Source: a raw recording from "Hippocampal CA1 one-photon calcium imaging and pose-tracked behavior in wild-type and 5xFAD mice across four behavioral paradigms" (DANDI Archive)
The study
An open collection of one-photon miniscope recordings from hippocampal CA1 of freely moving wild-type and 5xFAD mice in three open-field paradigms and a contextual fear task, some with saline or MK-801. It is meant for asking how CA1 cells represent place, movement, objects and context across days, genotypes and treatments.

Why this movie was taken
It is one of many sessions, not chosen for what it shows. A wild-type male, 6 months old, explores a 44 x 44 cm arena with four fixed objects, day 2 of 4; no drug is mentioned. Dorsal CA1 is imaged through a GRIN lens; neurons express GCaMP6s (brighter when calcium rises). Left: fluorescence, fixed contrast. Right: local rise above each pixel's 30th percentile, diffuse background removed, black 0 to white +14.1%; field-wide changes show only on the left. The clip lasts 59.52 s from 171 s into the session: 169 frames, about 0.35 s apart, each averaging 7 raw frames of motion-corrected, lossily compressed video. Pixels 2.22 µm. The animal is not shown. Scored behaviour: object 2 at 12.3-13.3 and 14.4-15.0 s, object 1 at 15.9-16.9 s, object 4 at 34.9-37.2 and 37.6-39.0 s; rearing at 26.3-27.1 and 46.8-48.3 s; mean speed 1-10 cm/s per 2 s.

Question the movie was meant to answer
Which cells show calcium changes, when, and do these relate to position, movement, rearing or objects?

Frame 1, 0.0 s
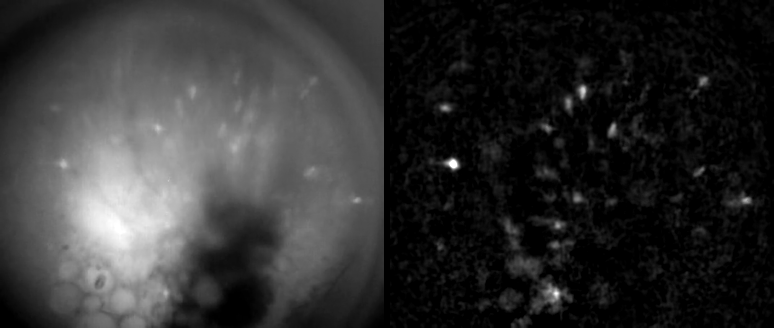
Dorsal CA1 pyramidal neurons, packed in a thin layer and shaped by inhibitory interneurons, combine input from CA3 and entorhinal cortex. In other work, many of them fire as place cells in one part of an arena, and some are influenced by objects or speed. Spike bursts open voltage-gated calcium channels, and calcium binding brightens GCaMP6s; the signal takes about a second to fade, so it reports recent bursts rather than single spikes. The CAG promoter used here is not neuron-type specific, so some active cells may be interneurons. This minute tests whether such events coincide with object visits or rearing; without the animal's track, place itself cannot be read from it.

At the start, a sparse subset of cells is already above baseline, as expected in CA1, where few cells are active at once. The strongest calcium rise is in one compact cell at the left side, with weaker ones scattered through the upper centre and right edge. These spots are roughly 20 µm across, fitting single somata, though the elongated ones may be tilted cells or lens-distorted. The broad glow is probably out-of-focus neuropil and deeper cells, and the dark patch probably blood or a vessel absorbing light. The rounded bodies at the lower edge, about 30-67 µm wide with sharp outlines, are mostly too large for CA1 somata, so I would not count them as neurons. A small bright spot among them is also active.

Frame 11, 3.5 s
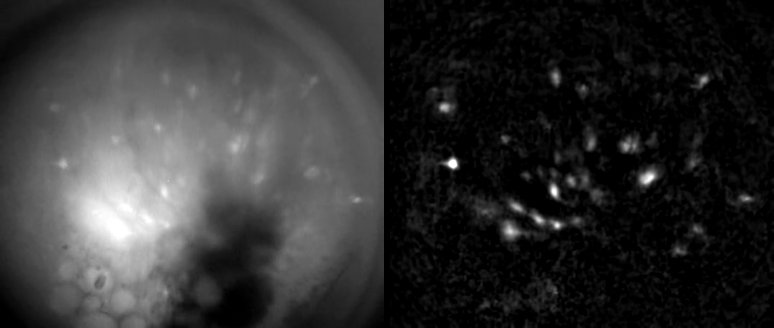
CA1 activity passes from one small set of cells to another, then many cells become active almost together. The left-hand cell that led at the start loses half its signal in about 0.5 s and is near baseline by about 2 s, while a cell in the bright lower-left tissue is already strong at 0.4 s and stays elevated. A neighbour joins by 1.4 s, a cell to the right of the dark patch by 1.8 s, and another beside the patch by 2.5 s. Between 2.5 and 3.5 s, about ten more somata brighten, including an arc of them beside the dark patch, and the left-hand cell returns at 3.2 s.

This near-synchrony could reflect shared excitatory drive, but cells firing independently could coincide in about these numbers. A burst such as accompanies sharp-wave ripples in other work would need electrical recording to show, and the mouse is speeding up from about 2 to 5 cm/s, whereas ripples favour pauses. The left-hand cell's fall is a plausible GCaMP6s decay after a brief burst, like that of other cells here. The large bodies dim over several seconds without losing sharpness, so focus is not needed to explain these changes. No object visit or rearing is scored yet.

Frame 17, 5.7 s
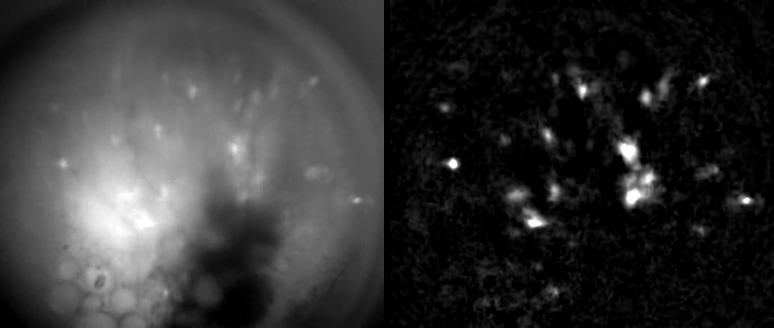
CA1 reaches its busiest state so far as the mouse runs at about 10 cm/s, adding cells in steps rather than in a single burst. The arc of cells left of the dark patch dims over roughly 1-1.5 s, a plausible GCaMP6s decay after a brief shared burst. Meanwhile the cell above the dark patch stays elevated; one neighbour joins it from 3.9 s and another at 5.3 s, strongest at 5.7 s, as the cell just above them climbs from about 5.0 s. An upper-centre cell rises from 4.6 s, and a lower-left cell brightens sharply by 5.3 s. Fluorescence across the whole field climbs at the same time, so neuropil and out-of-focus cells probably join in.

This spread over some 2 s is too slow for one ripple-like event. It would fit cells taking turns as the mouse moves, or a general rise in excitation with running, since CA1 pyramidal cells whose firing rises with speed are described in rats (PMC6989659). Neighbouring CA1 cells need not share place fields, and overlapping glow may exaggerate the cluster. The tissue moves by less than 2 µm between 5.3 and 5.7 s, far less than a soma, so movement may alter shapes but does not create the cluster. No scored object visit or rearing accompanies it.

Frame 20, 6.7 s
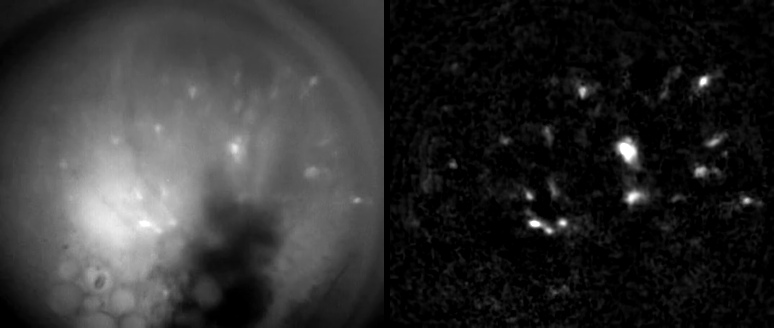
CA1 recruits a small cluster in the lower left while much of the earlier active set falls silent. Beside the lower-left cell that had already risen, a neighbour brightens by 6.0 s and a third, weaker spot by 6.4 s, each about 40 µm from the last. Over the same second, the left-hand cell, the upper pair right of centre and the right-hand neighbour above the dark patch fade. The cell higher above that patch stays saturated throughout, which fits continued bursting or slow calcium clearance, while the one below it starts to dim. By 6.7 s an elongated cell near the right edge brightens.

The stepwise recruitment probably reflects separate inputs reaching cells with different thresholds; three spots one frame apart do not establish a travelling signal. The field shifts by about 2 µm around 6.4 s, which can sharpen or distort spot edges but is too little to make new somata appear. The left-hand cell halves in about 1 s, an ordinary decay. The mouse has slowed to about 3 cm/s and is in the centre zone from 6.0 s, so the turnover could reflect its change of place or pace; no object visit or rearing is scored.

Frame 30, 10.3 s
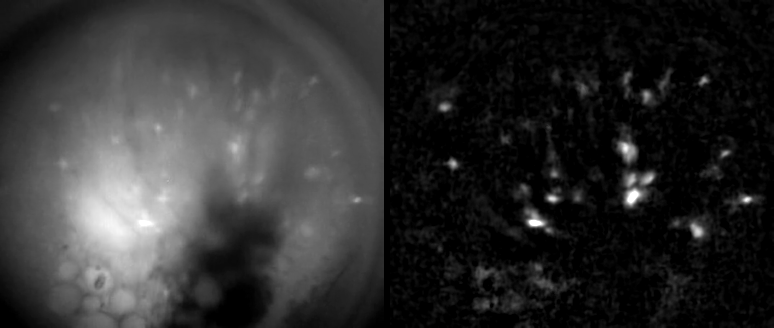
CA1 turns over its active set while three strong cells dip and recover together. The cell above the dark patch, saturated until about 7.1 s, and the cell below it both decline to a low at 8.1 s, as does the leading lower-left cell far from them; all three climb again at 8.5 s. That common dip suggests a shared lull in drive, or more inhibition, on top of each cell's own input. Afterwards they diverge: the lower cell saturates again, the upper one regains only part of its signal, and the lower-left leader rebounds while its farthest partner fades. Two close neighbours above the patch emerge by 9.6-10.3 s.

Other cells contribute shorter events: one on the right peaks around 7.4 s and halves in about 0.7 s, a far lower-left cell brightens at 7.4 s as the mouse enters a corner, and an elongated pair in the upper centre is active from 7.8 s and fading by 10.3 s. The left-hand cell starts to return at 9.2 s and is clear by 9.9 s, before glow in the large lower bodies becomes obvious at 10.3 s, so this looks like a genuine, modest event. No object visit or rearing coincides.

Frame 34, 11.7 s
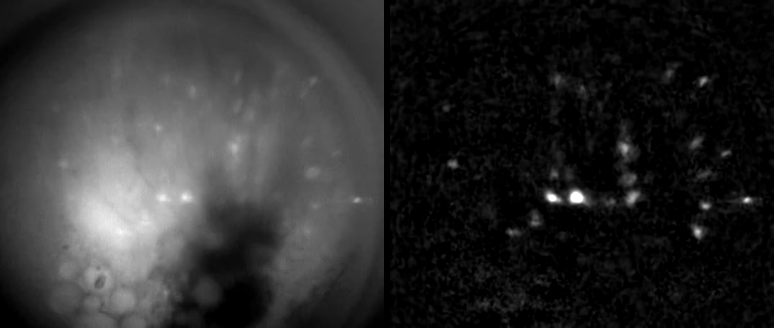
One CA1 cell beside the upper left border of the dark patch starts a strong calcium event while most of the previously active set winds down. It is weakly above baseline at 10.3 s, clearly bright by 10.6 s and saturated on the right from 11.0 s through 11.7 s, which fits a sustained spike burst adding calcium faster than the cell clears it. Its neighbour, about 55 µm to the left, first dims and then brightens sharply only at 11.7 s, so the two are probably driven separately despite lying side by side.

Meanwhile the lower-left leader loses most of its signal by 11.0-11.3 s, the cluster above the dark patch dims gradually, and several upper cells fade. Fluorescence falls over the whole field too, and the large lower bodies dim with it, so less general activity probably accompanies these losses; the mouse is nearly still, at about 2 cm/s.

The rise begins about 1.7 s before the object 2 visit is scored, while the mouse is still in a corner. It could reflect that location, or the object nearby, but one occurrence cannot show either.

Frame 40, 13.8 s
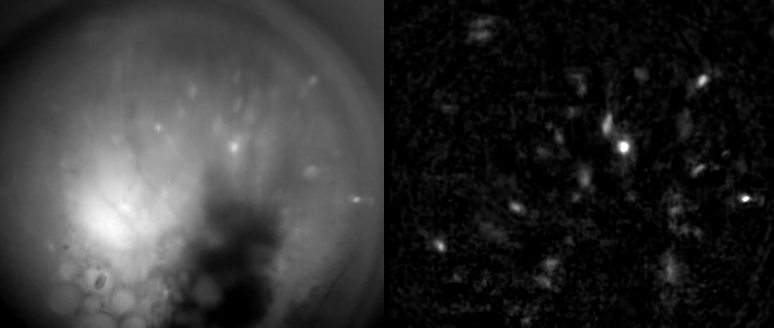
CA1 replaces one active set with another across the object 2 visit (12.3-13.3 s). The border cell beside the dark patch is already past its peak and down to half by about 12.4 s; its partner stays strong until 12.4 s, and both are weak by 13.5 s, as expected when bursting stops and GCaMP6s slowly releases calcium. The border cell's drive therefore probably peaked before the visit was scored, which fits approach or location better than contact; its partner's drive may have lasted to the start of contact.

A blurred patch near the upper left edge jumps up at 12.4 s, just as the visit begins, and declines through 14 s. It is probably an out-of-focus cell, and it is the one site here whose onset matches contact; a single coincidence among many sites proves little.

The lower cells of the cluster above the dark patch fade, while its upper cell, which was at a low near 11.7 s, recovers slowly through 13.8 s. That divergence argues for separate inputs. At 13.8 s, several spots, including an elongated one beside that cell and one at far lower left, appear or sharpen. The field moves by about 2 µm between 13.1 and 13.8 s, so movement probably contributes to that change.

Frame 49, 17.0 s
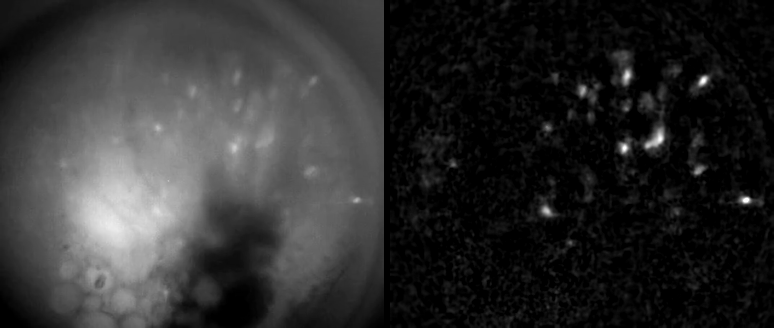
CA1 shifts its activity to the left border of the dark patch during the second object 2 visit (14.4-15.0 s), then to upper cells around the object 1 visit (15.9-16.9 s). A border cell begins to rise at 14.5 s and is saturated by 14.9 s, with weaker spots to its left. It lies within about 4 µm of the earlier border cell, and the weaker spot about 55 µm to its left matches that cell's partner, so this is almost certainly the same pair firing again. Two events near object 2 would fit a recurring location or object-related input, but the first began almost 2 s before contact, so touching the object is not required. The border signal weakens and spreads into neighbours by 15.6 s and is gone by 17.0 s.

The upper cell above the patch dims by 14.9 s, then partly recovers, arguing against one drive shared with the border cell. Two upper-centre cells rise at 15.6-16.3 s, starting before object 1 contact, and the left-hand cell has a weak event peaking at 16.3 s. A curved patch, probably overlapping cells, saturates within one frame at 16.7 s, during the visit, followed by a cell above it at 17.0 s. Tissue movement is small then, so a fresh burst is likely. The mouse crosses the centre at about 8-9 cm/s, so location and running are equally possible drives.

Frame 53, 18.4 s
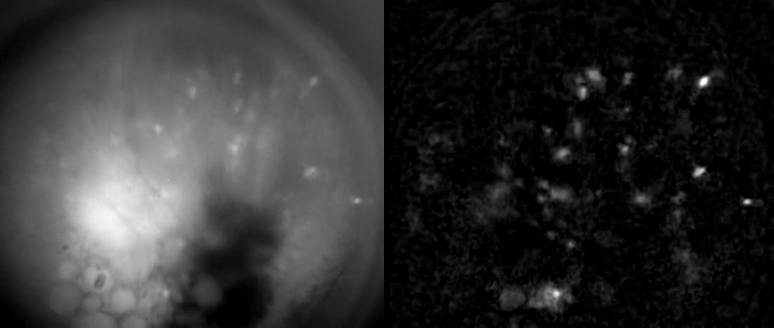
CA1's active set shrinks in the upper centre and shifts toward the lower left just after the object 1 visit ends (16.9 s). The curved patch is nearly gone by 17.7 s, a quick but ordinary fall after a short burst, while the cell beside it stays strong until then and fades by 18.4 s, so they may have received separate drive. At the lower left, the leading spot weakens as a neighbour about 30 µm away rises at 17.4 s and fades after 17.7 s. A cell at the top of the dark patch appears at 17.4 s and declines gradually, as GCaMP6s would after a short burst.

A small spot among the large lower bodies climbs from 17.4 s inside a spreading halo, and the body beside it brightens too. The bodies keep their outlines, so they probably just pass light from active tissue around them; the spot itself may be a cell lying between them. Broad patches also emerge in the nearby lower-left tissue, probably out-of-focus cells and neuropil. The upper-right cell stays strong, and the cell below it remains active, so the loss is not field-wide. Activity outlasting the visit could be lingering calcium or continued firing; neither establishes object coding.

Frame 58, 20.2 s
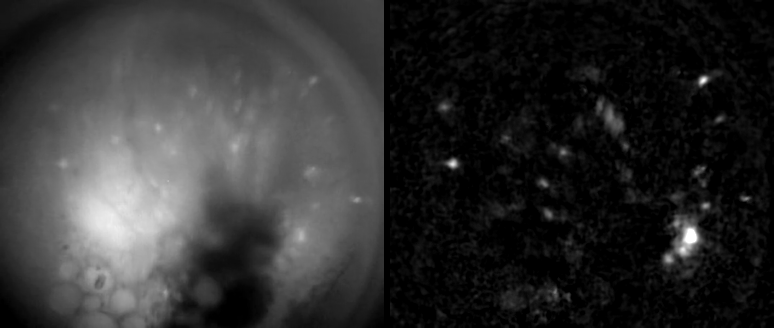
CA1 recruits a local group of cells along the right border of the dark patch. One spot there rises within a diffuse halo at 18.8 s, a neighbour about 40 µm away joins it by 19.5 s, and a third cell, on the opposite side of the first, jumps to saturation at 20.2 s. That abrupt rise fits a strong spike burst, while the halo is probably neuropil or out-of-focus cells. The stepwise order suggests separate drive or thresholds, not a spreading signal.

Other cells turn over on their own schedules. The spot among the large lower bodies peaks at 18.8 s and halves within about a second, much as a calcium event would. Elongated upper-centre cells rise from 19.1 s and begin to fade by 20.2 s, two spots left of the patch are active mainly at 19.5-19.8 s, and the upper-right cell stays active throughout.

The left-hand cell brightens from 19.8 s as glow in the large lower bodies fades, so the two do not follow one another. Field brightness drops abruptly at 19.1 s while the lens rim brightens, which points to a brief optical change there, not only to neurons falling quiet. No scored behaviour accompanies these events, and they start almost 2 s after the object 1 visit.

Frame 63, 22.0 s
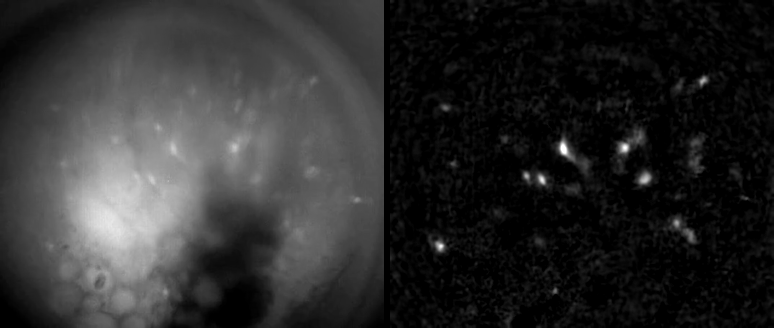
CA1 moves its activity from the right border of the dark patch to cells left of and above it. The border cell holds until 20.5 s, then declines through 22.0 s, the fall expected when bursting stops and calcium is cleared. A pair left of the patch brightens in turn, one cell by 20.5 s and its neighbour by 20.9 s, then an elongated cell above them by 21.3 s. Cells above the patch follow at 21.3-22.0 s, with one far lower left appearing at 21.6 s. This staggered recruitment fits separate inputs better than one shared burst.

The elongated cell brightens together with a tail some 60 µm long, visible in the unprocessed fluorescence as a thin line running from the soma to a blurred end. It is probably a dendrite filling with calcium as its soma bursts, though an overlapping neighbour is possible.

The left-hand cell peaks at 20.5-20.9 s and nearly vanishes by 22.0 s. It halves in about 0.8 s, like the border cell, and the glow of the large lower bodies declines only slowly over this time without blurring, so a short burst explains the event without a focus change. No scored behaviour coincides.

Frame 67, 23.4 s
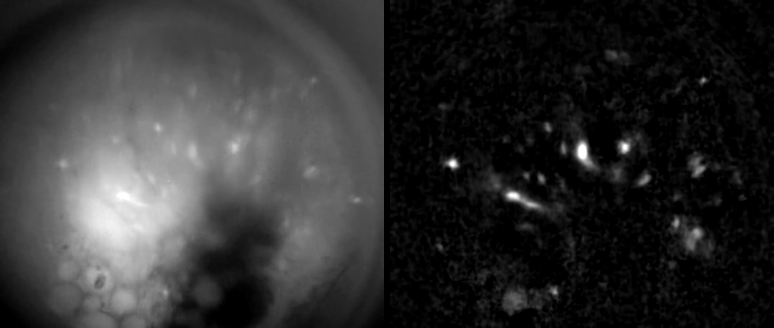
CA1 switches on two strong cells almost together while several earlier ones wind down. From 22.0 to 23.0 s turnover is gradual: the far lower-left cell fades, the elongated cell weakens, and a spot with a curved extension brightens by 22.7 s beside the pair left of the dark patch. Within one frame, by 23.4 s, a cell in the bright lower-left tissue lights up with a process, together about 100 µm long, and another appears about 50 µm to the right of the elongated cell, which dims. The long process probably is a dendrite carrying burst-driven calcium.

The second cell has a short tail of its own. Where the elongated cell's tail ran at 22.0 s there is almost no signal now, so that tail probably belonged to the elongated cell and not to this neighbour.

The left-hand cell brightens from 23.0 s, and the whole field, including the light passing through the lower bodies, brightens by 23.4 s as the mouse runs at about 7 cm/s. The tissue hardly moves over these frames, so real bursts on top of a general rise in activity explain the change better than a focus shift. No object visit or rearing coincides.

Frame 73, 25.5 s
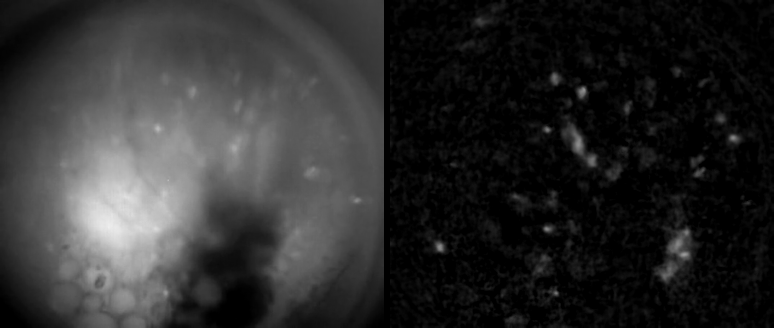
CA1 lets its strongest ensemble go quiet while weaker, more diffuse activity replaces it. The lower-left cell, the elongated cell left of the dark patch and the left-hand cell stay strong until about 24.1 s, then nearly fade by 25.2 s. The lower-left cell's process extends furthest at 23.7 s and fades with its soma, supporting the dendrite reading. Its neighbours below recruit in steps at 23.7, 24.1 and 24.4 s and mostly outlast it, so they probably receive separate drive.

From 24.8 s, tissue along the right border of the dark patch brightens over more than 100 µm, probably several blurred cells plus neuropil. A long patch with a spot at its end emerges at 25.2 s near the fading elongated cell, more likely overlapping cells than one soma. A far lower-left cell appears at 25.5 s, just as the mouse reaches a corner.

The strong cells halve in about 0.7 s each, the usual pace after short bursts here, so their shared loss needs no focus shift. Field brightness steps down by about 4% at 25.2 s with little tissue movement, a fall that neuropil quieting could partly explain. The loss precedes the 26.3 s rearing, so rearing itself cannot have caused it.

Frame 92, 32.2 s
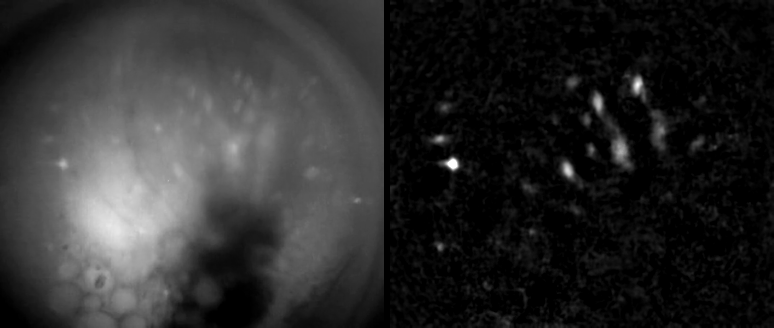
CA1 passes through several small active sets across the rearing (26.3-27.1 s) and the quiet stretch after it. The far lower-left cell starts at 25.5 s, near the time the mouse enters a corner (25.6 s), is at full strength by 25.9-26.2 s, before rearing is scored, and falls from 26.9 s. A cell above the dark patch switches on at 26.2 s and also declines during the rearing, so neither is clearly triggered by the posture. The upper one partly recovers by 29.1 s and the lower-left one returns by 30.1 s, again in a corner but without rearing; location is at least as good an explanation.

By 27.6 s an elongated cell saturates with a thin curved process at the same site and angle as the one at 21.3-22.0 s, which strengthens the dendrite reading. By 29.1 s a burst peaks in or beside a cell left of it. The left-hand cell returns at 29.4 s, decays by half, then fires a second burst at 32.2 s. The large lower bodies show no matching glow, so these are probably genuine firing.

By 32.2 s several elongated upper cells are active, two joined by a faint bridge that could be dendrite or overlap. Object 4 is not scored until 34.9 s.

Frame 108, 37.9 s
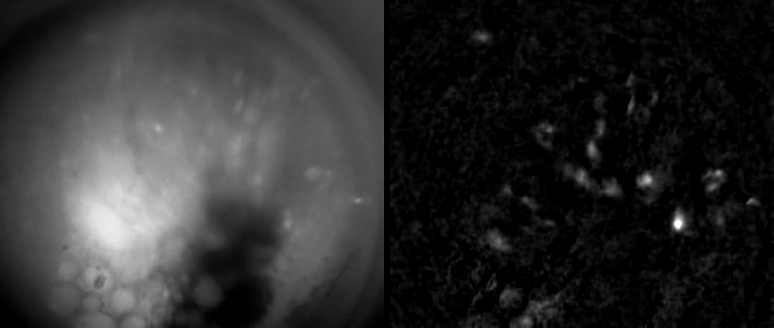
CA1 hands its activity from the left-hand and upper cells to cells around the dark patch as the mouse investigates object 4 (34.9-37.2 s, then from 37.6 s) at only 1-3 cm/s. Before contact, a close pair in the bright lower-left tissue lights up by 33.3 s and an upper-centre cell by 34.0 s, while the elongated upper cells weaken. The pair's brighter member fades first, leaving its partner active at 35.1 s, so they probably receive separate drive.

Two cells about 145 µm apart, one at the patch's upper left border and one above it, rise at 35.8 s and peak by 36.1 s, about 1 s into the first visit. The right one is still clear at 37.9 s, whereas the left one gives way to a diffuse arc, perhaps neighbouring cells and neuropil. Location, slowing or object input could drive them; one encounter cannot separate these.

By 37.9 s a right-border cell saturates within one frame, fitting a fresh burst. The blurred patch near the upper left edge, which came on with object 2, returns at 37.6 s as the second visit starts, though it was silent in the first one. Different parts of the tissue shift by 1-2 µm in different directions at 37.6-37.9 s, which probably breaks several steadily bright cells into rings or fragments.

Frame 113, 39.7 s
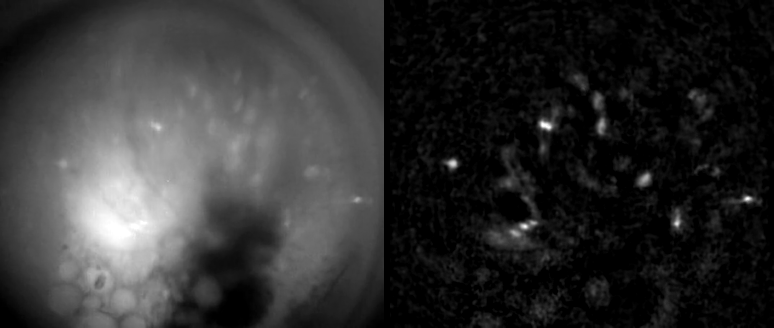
CA1 recruits new cells in steps during the second object 4 visit (37.6-39.0 s), while the right-border cell beside the dark patch finishes its burst. That cell peaks at about 38.3 s and then dims, halving in about 1.1 s, a plausible GCaMP6s decay. A lower-left cell starts at 38.3 s and a close neighbour joins by 38.6 s. They lie some 75-100 µm from the pair that fired at 33.3 s, so they are different cells; the neighbour is at the site of the lower-left leader of 5-10 s, which fired then with no object in contact. An upper-centre cell switches on within one frame at 38.6 s and fades by 39.7 s, while a cell to its left, also active from 34.0 s, rises again from 39.0 s and outlasts the visit. The blurred upper left patch stays on until the visit ends. These different onsets and decays favour separate inputs, although all could share the mouse's location or pace.

Field brightness steps up by about 4-5% at 39.3 s with a small tissue movement, and a curved band surrounds a dark gap in the bright lower-left tissue, probably an effect of that step and background removal and not a ring of active cells. The left-hand cell's return at 39.7 s is a compact rise at its usual site, so it is probably a real event.

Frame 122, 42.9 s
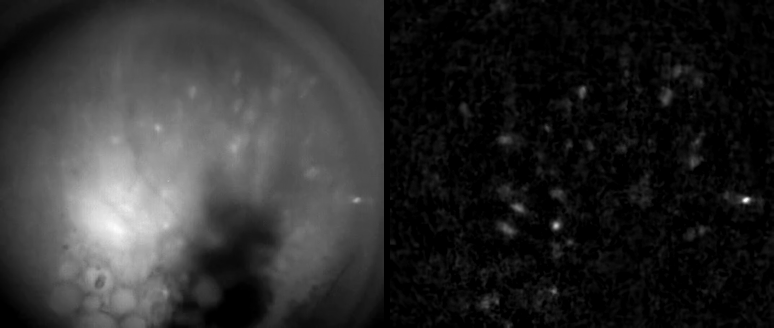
CA1 activates many cells as the mouse leaves object 4 and speeds up to about 10 cm/s, then falls to a sparse set as it slows. By 40.4 s a cell in the upper part of the bright lower-left tissue, several upper cells and an elongated patch above the dark patch brighten, while the left-hand cell strengthens; most fade over the next 1-2 s. Fluorescence rises across the whole field too, and the lower bodies brighten with it at unchanged sharpness, so general excitation during running explains the episode better than a focus shift. It begins about 1 s after the object visit ends.

The upper-centre cell that rose at 39.0 s declines more gradually, as expected for calcium clearance, with a faint process below it that is probably a dendrite. The right-edge cell instead strengthens by 41.8 s and stays bright, so not everything is fading together. Left of the dark patch, a round glow at 41.1-41.8 s, roughly 60 µm wide, is too large for one soma; a compact cell just above it peaks at 42.5 s.

The ring around the dark gap disappears as the field dims. The mouse enters the centre zone at 42.0 s and slows to about 4 cm/s; no object visit or rearing is scored.

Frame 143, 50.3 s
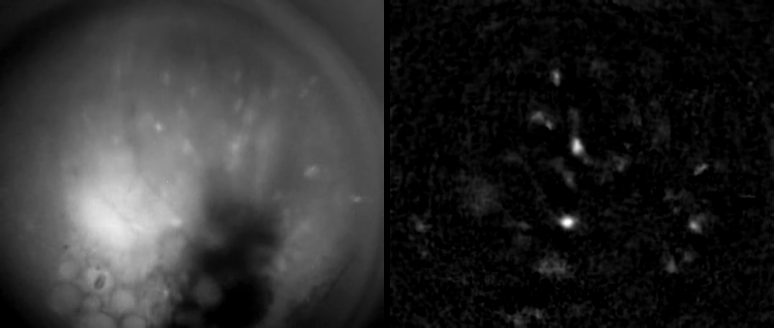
CA1 fires two strong bursts about a second before the second rearing (46.8-48.3 s), lets them decay as it begins, and recruits other cells during and after it. In the upper right, one cell is active at 42.9-45.0 s and fades as a neighbour about 50 µm away rises at 45.3 s and saturates at 45.7 s. At 45.7 s the elongated cell with the thin process also fires again, at the same site as at 21.3 and 27.6 s. Both bursts precede rearing, so the posture cannot have triggered them. Each halves in about 1 s, an ordinary GCaMP6s decay, and both are already fading when rearing starts.

The far lower-left cell appears at 46.8 s, just after the mouse enters a corner (46.7 s), stays bright through 48.5 s and weakens by 48.9 s. It is at the site active around the first rearing, but it also returned in a corner without rearing, so the posture link stays tentative. From 47.8 s the spot among the large lower bodies brightens within a halo and peaks at 48.2 s, probably a local event in or around a cell there.

A cell right of the dark patch peaks at 48.5 s as rearing ends. A cell above the patch's left side saturates by 49.6 s with a faint process, probably a dendrite, and a left-border cell follows by 50.0 s.

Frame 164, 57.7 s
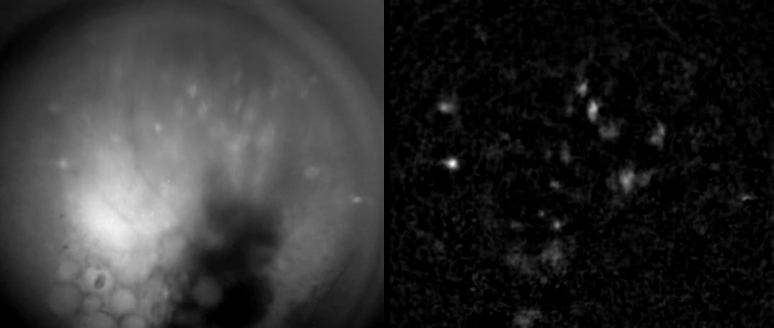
CA1 falls to its quietest state while the mouse barely moves (about 1 cm/s at 50-56 s), then recruits a broader group above the dark patch before it sets off. The left-border cell declines slowly from about 51 s to a faint trace by 54-55 s, while the cell above it dims, fires again around 53 s, and fades by 55.6 s. A cell to their upper left peaks at 51.0 s and fades by 53.5 s, so the three probably receive different drive. The far lower-left cell is active from 53.1 s and peaks at 54.6 s without a scored rearing, which weakens the rearing link further.

A blurred patch above the dark patch emerges from 53.9 s, and by 55.3 s several upper cells join it; at 56.0 s a cell in a row above the dark patch switches on within one frame, and by 56.7 s new spots join. Some lie about 25-35 µm from the earlier active cells, so they are probably neighbours. This group fires while the mouse is nearly still in a corner, so it could be rest-related reactivation as well as a response to that place; electrical recording would be needed to tell.

The blurred upper left patch returns at 56.0-57.4 s with no object visit, so it is not tied to contact. The left-hand cell becomes strong, though not saturated, by 57.7 s, with another above it.

